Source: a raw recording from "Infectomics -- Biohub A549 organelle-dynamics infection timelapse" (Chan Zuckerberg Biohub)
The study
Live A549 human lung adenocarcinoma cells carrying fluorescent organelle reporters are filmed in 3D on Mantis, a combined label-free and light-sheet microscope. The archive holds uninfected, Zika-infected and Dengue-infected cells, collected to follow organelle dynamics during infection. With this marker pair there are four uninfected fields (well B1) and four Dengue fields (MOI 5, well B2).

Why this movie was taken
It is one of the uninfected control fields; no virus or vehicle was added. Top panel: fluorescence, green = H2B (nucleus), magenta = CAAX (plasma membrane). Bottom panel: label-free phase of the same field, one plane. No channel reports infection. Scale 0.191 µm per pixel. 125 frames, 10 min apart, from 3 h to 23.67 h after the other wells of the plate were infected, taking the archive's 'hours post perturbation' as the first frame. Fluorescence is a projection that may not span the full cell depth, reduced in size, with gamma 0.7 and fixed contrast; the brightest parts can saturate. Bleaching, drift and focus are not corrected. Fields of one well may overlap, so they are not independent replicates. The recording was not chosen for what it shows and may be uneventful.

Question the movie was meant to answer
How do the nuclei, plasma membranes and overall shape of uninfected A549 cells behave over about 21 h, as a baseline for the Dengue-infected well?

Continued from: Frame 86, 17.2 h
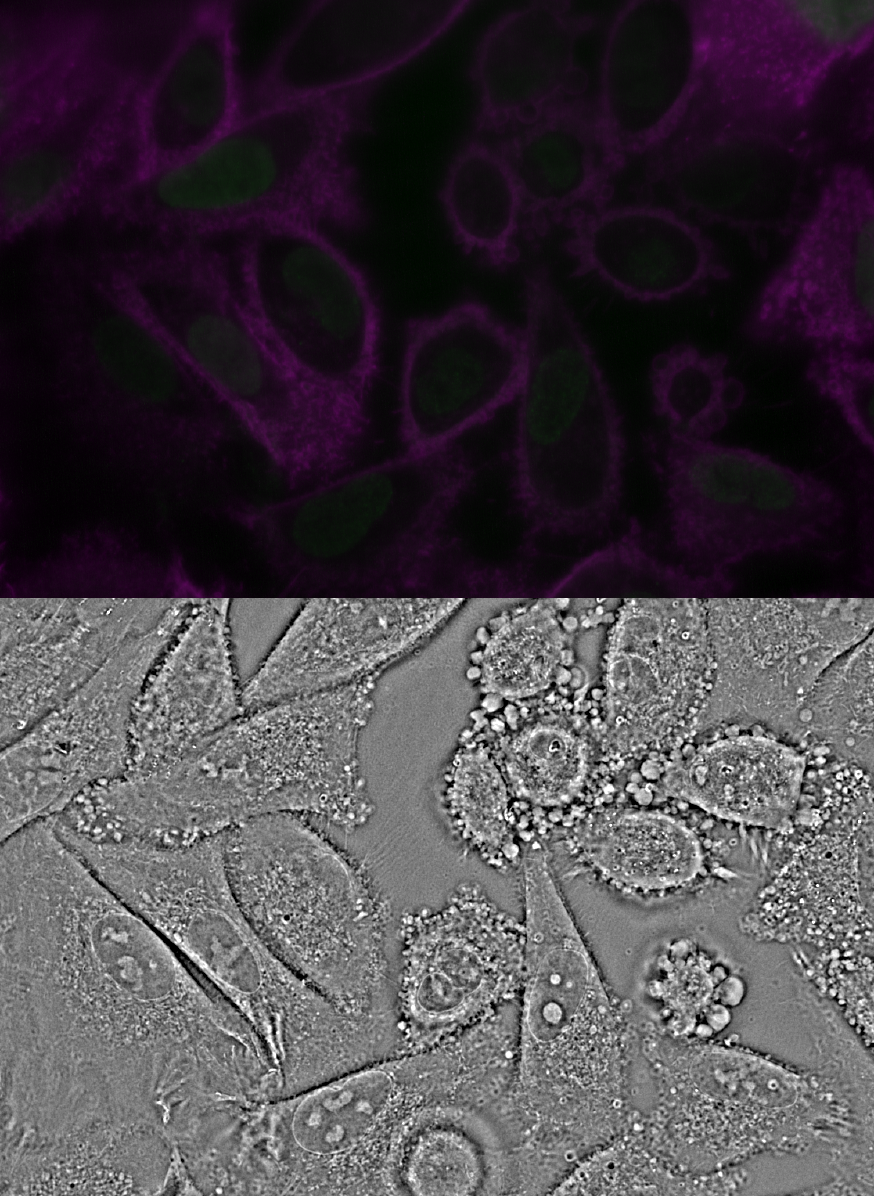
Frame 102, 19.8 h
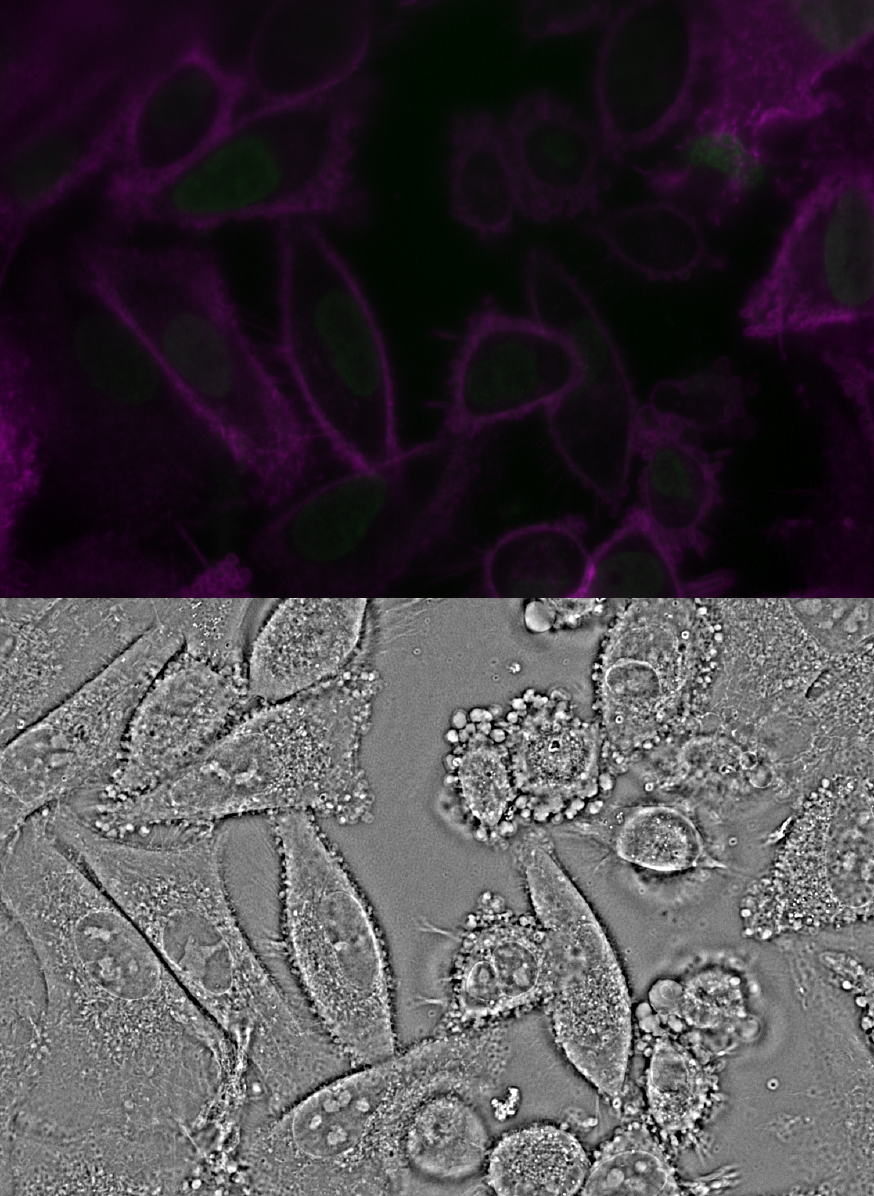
Contraction now pulls single cells out of the sheet, and one of them is probably dying. The cell to the right of the central cluster releases its far edge, and from about 17.5 h it pushes out large blebs. By 19.0 h it is a detached, elongated body with one bulging end and a thin tail, as when cortical tension drives fluid into a weak spot. It still blebs at 19.3 h, but by 19.5 h it has collapsed into a low-contrast remnant whose CAAX rim is gone. Between 19.5 and 19.7 h H2B signal there jumps about eightfold to a granular, nucleus-sized patch. Membrane rupture, with the nucleus condensing or dropping into the imaged depth, is probable, though respreading could also bring the nucleus back into depth.

The flat lower-right cell draws in within half an hour, leaving retraction fibres. The oval cell below the dying one rounds up, and the former polygon narrows to a spindle. Beside that spindle's notched nucleus a small H2B-labelled body is distinct from 17.5 to about 18.8 h, possibly a detached micronucleus. One cluster cell moves away, so contacts there remain breakable. No mitotic chromatin is visible, and the domed cell has now been round for over nine hours.

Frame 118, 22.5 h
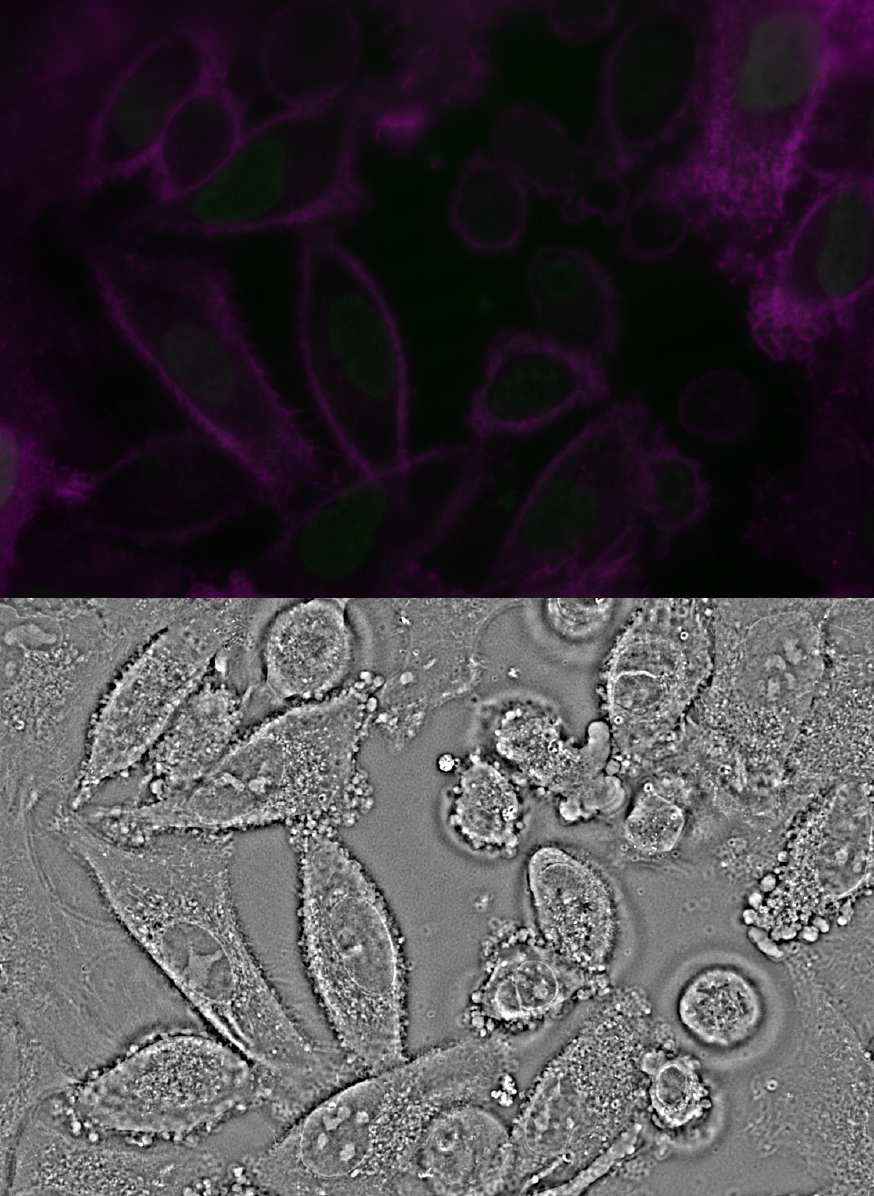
Contraction keeps releasing cells, but some of it is now reversed, so rounding here does not by itself mean death. A round, thick-edged cell that came into view at the bottom edge at about 19.2 h flattens from 20.3 h into a broad polygon with a visible H2B nucleus, probably by renewed adhesion. It is not the long-domed cell, which keeps its round outline beside it, though with a fainter edge.

Elsewhere tension still wins. The flat lower-left cell draws into a blebbing oval between 21.7 and 22.0 h, and the long spindle frees its lower tip and shortens to an egg shape by 22.5 h. One cluster cell repeatedly inflates and retracts large blebs, as when the cortex detaches from the membrane and actomyosin reassembles. The heavily blebbed lower-right cell instead smooths into a sphere by 22.0 h without visible chromatin, so detachment, death or mitosis remains unresolved.

The granular H2B patch at the collapsed remnant fades by 21.7 h without restoring a nucleus there, while CAAX-rich membrane of a neighbour lies over the site. This favours rupture over respreading, though the patch may have bleached or left the imaged depth.

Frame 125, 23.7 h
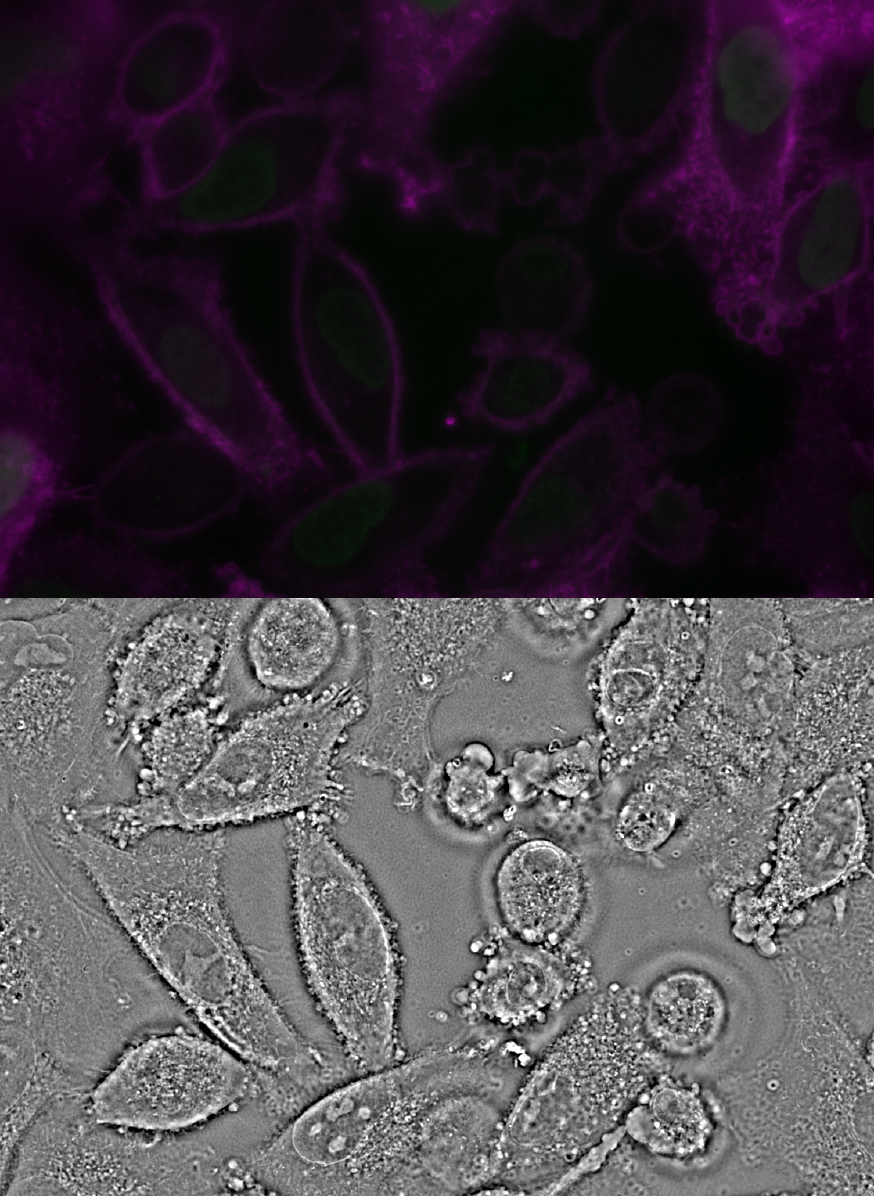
Contraction and blebbing persist to the end of the recording, but most cells keep intact membranes and whole nuclei. The cluster cell inflates broad blebs at 22.7 h, shrinks them by 23.0 h, swells again by 23.5 h and has partly retracted by 23.7 h, while its partner, finely blebbed before, now also inflates a large one. Such repeated recovery suggests living cells whose actomyosin cortex keeps reassembling, though it does not exclude later death.

The central oval cell draws into a near-sphere by 23.3 h. The upper-left oval frees its long tail only in the last ten minutes, probably as an adhesion fails. The lower-left cell loses its beads and becomes smooth, so blebbing can subside while a cell stays contracted. A flat neighbour spreads a CAAX-rich front into the upper gap, showing that protrusion continues.

The lower-right sphere remains undivided, without visible chromatin, so its fate is unresolved. As a baseline, this uninfected field shows two early divisions followed by widespread contraction; rounding or blebbing alone cannot identify a Dengue effect.

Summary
A549 cells hold a flat sheet by balancing actin-driven spreading and adhesion against actomyosin contraction. At 3.0 h, oval interphase nuclei lay in broad cells whose CAAX-rich margins overlapped. One cell passed from prophase at 3.2 h to prometaphase at 3.3 h and probably began cytokinesis by 4.0 h, although only one daughter nucleus was clear. A second cell divided by 4.3 h, and its two nuclei were distinct by 4.8 h. Through 7 h, daughters respread and neighbours repeatedly opened and covered gaps. From about 8 h the balance shifted: margins withdrew, leaving retraction fibres. By 14.5 h central cells were oval and beaded, probably with blebs, while others still crawled. Contraction then spread, and bare substrate grew from about 1% of the field at 7 to 8 h to about 11% from 18 h. One cell probably ruptured by 19.5 h, and another, newly in view, reflattened from 20.3 h. By 23.7 h spindles, spheres and blebbing cells mixed with flat ones, and many nuclei remained whole.

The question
The movie answers partly. It clearly shows changing shape: a nearly confluent sheet at 3.0 h, rounding for division at 3.7 h, spread cells at 5.8 h, beaded contraction at 14.5 h and broken contacts at 23.7 h. CAAX changes from wide, ruffled overlaps to thin rims around narrowed cells, but part of that change, from about 9.5 h, probably comes from the imaged layer moving up from the substrate. Visible nuclei mostly stay oval or lobed, and a deep cleft in one stayed nearly unchanged for over six hours. Fading labels and limited depth obscure late nuclei, so deaths and divisions cannot be counted reliably. These cells became unhealthy or stressed without virus, so this is a baseline for the imaging conditions, not undisturbed growth. It is typical of its well: the other three control fields also fade steeply and gain rounded, blebbing cells. One Dengue field examined does the same, so these shapes alone do not separate the wells.

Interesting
1. Contraction follows steep fading of both reporters: by 5.8 h the brightest H2B signal had dropped by about 90% or more and average CAAX by about 70%. Bleaching alone cannot cause contraction, but the light dose might; in other cells, light harms them in a dose-dependent way (PMC11567556). Confidence is low to moderate, since medium, temperature or pH could contribute. Compare unilluminated and phase-only fields, graded light doses and an oxidative-stress reporter.

2. I identified no completed division after the first pair, despite about 19 more hours, and none was obvious after about 6 h in phase frames sampled every half hour from the other control fields. This could mean cell-cycle arrest after light damage; confidence is low because cells moved and chromatin often left the imaged depth. A FUCCI reporter, EdU labelling and γH2AX staining would test it.

3. Two nuclei suggest faults. The only daughter nucleus found after the first division was deeply lobed and no sister nucleus was located, so failed cytokinesis or a sister outside the imaged depth are both possible; the small rounded cell later beside it is a separate, weakly labelled neighbour. Another nucleus budded between 14.5 and 15.0 h, and a small H2B body lay beside it from 17.5 h. Contractile rupture could explain this, since forcing actomyosin contraction ruptures A549 nuclei (PMC5527285), but confidence is low. Full-depth lineage tracking, a lamin marker, a nuclear-import reporter and myosin inhibition would test these.

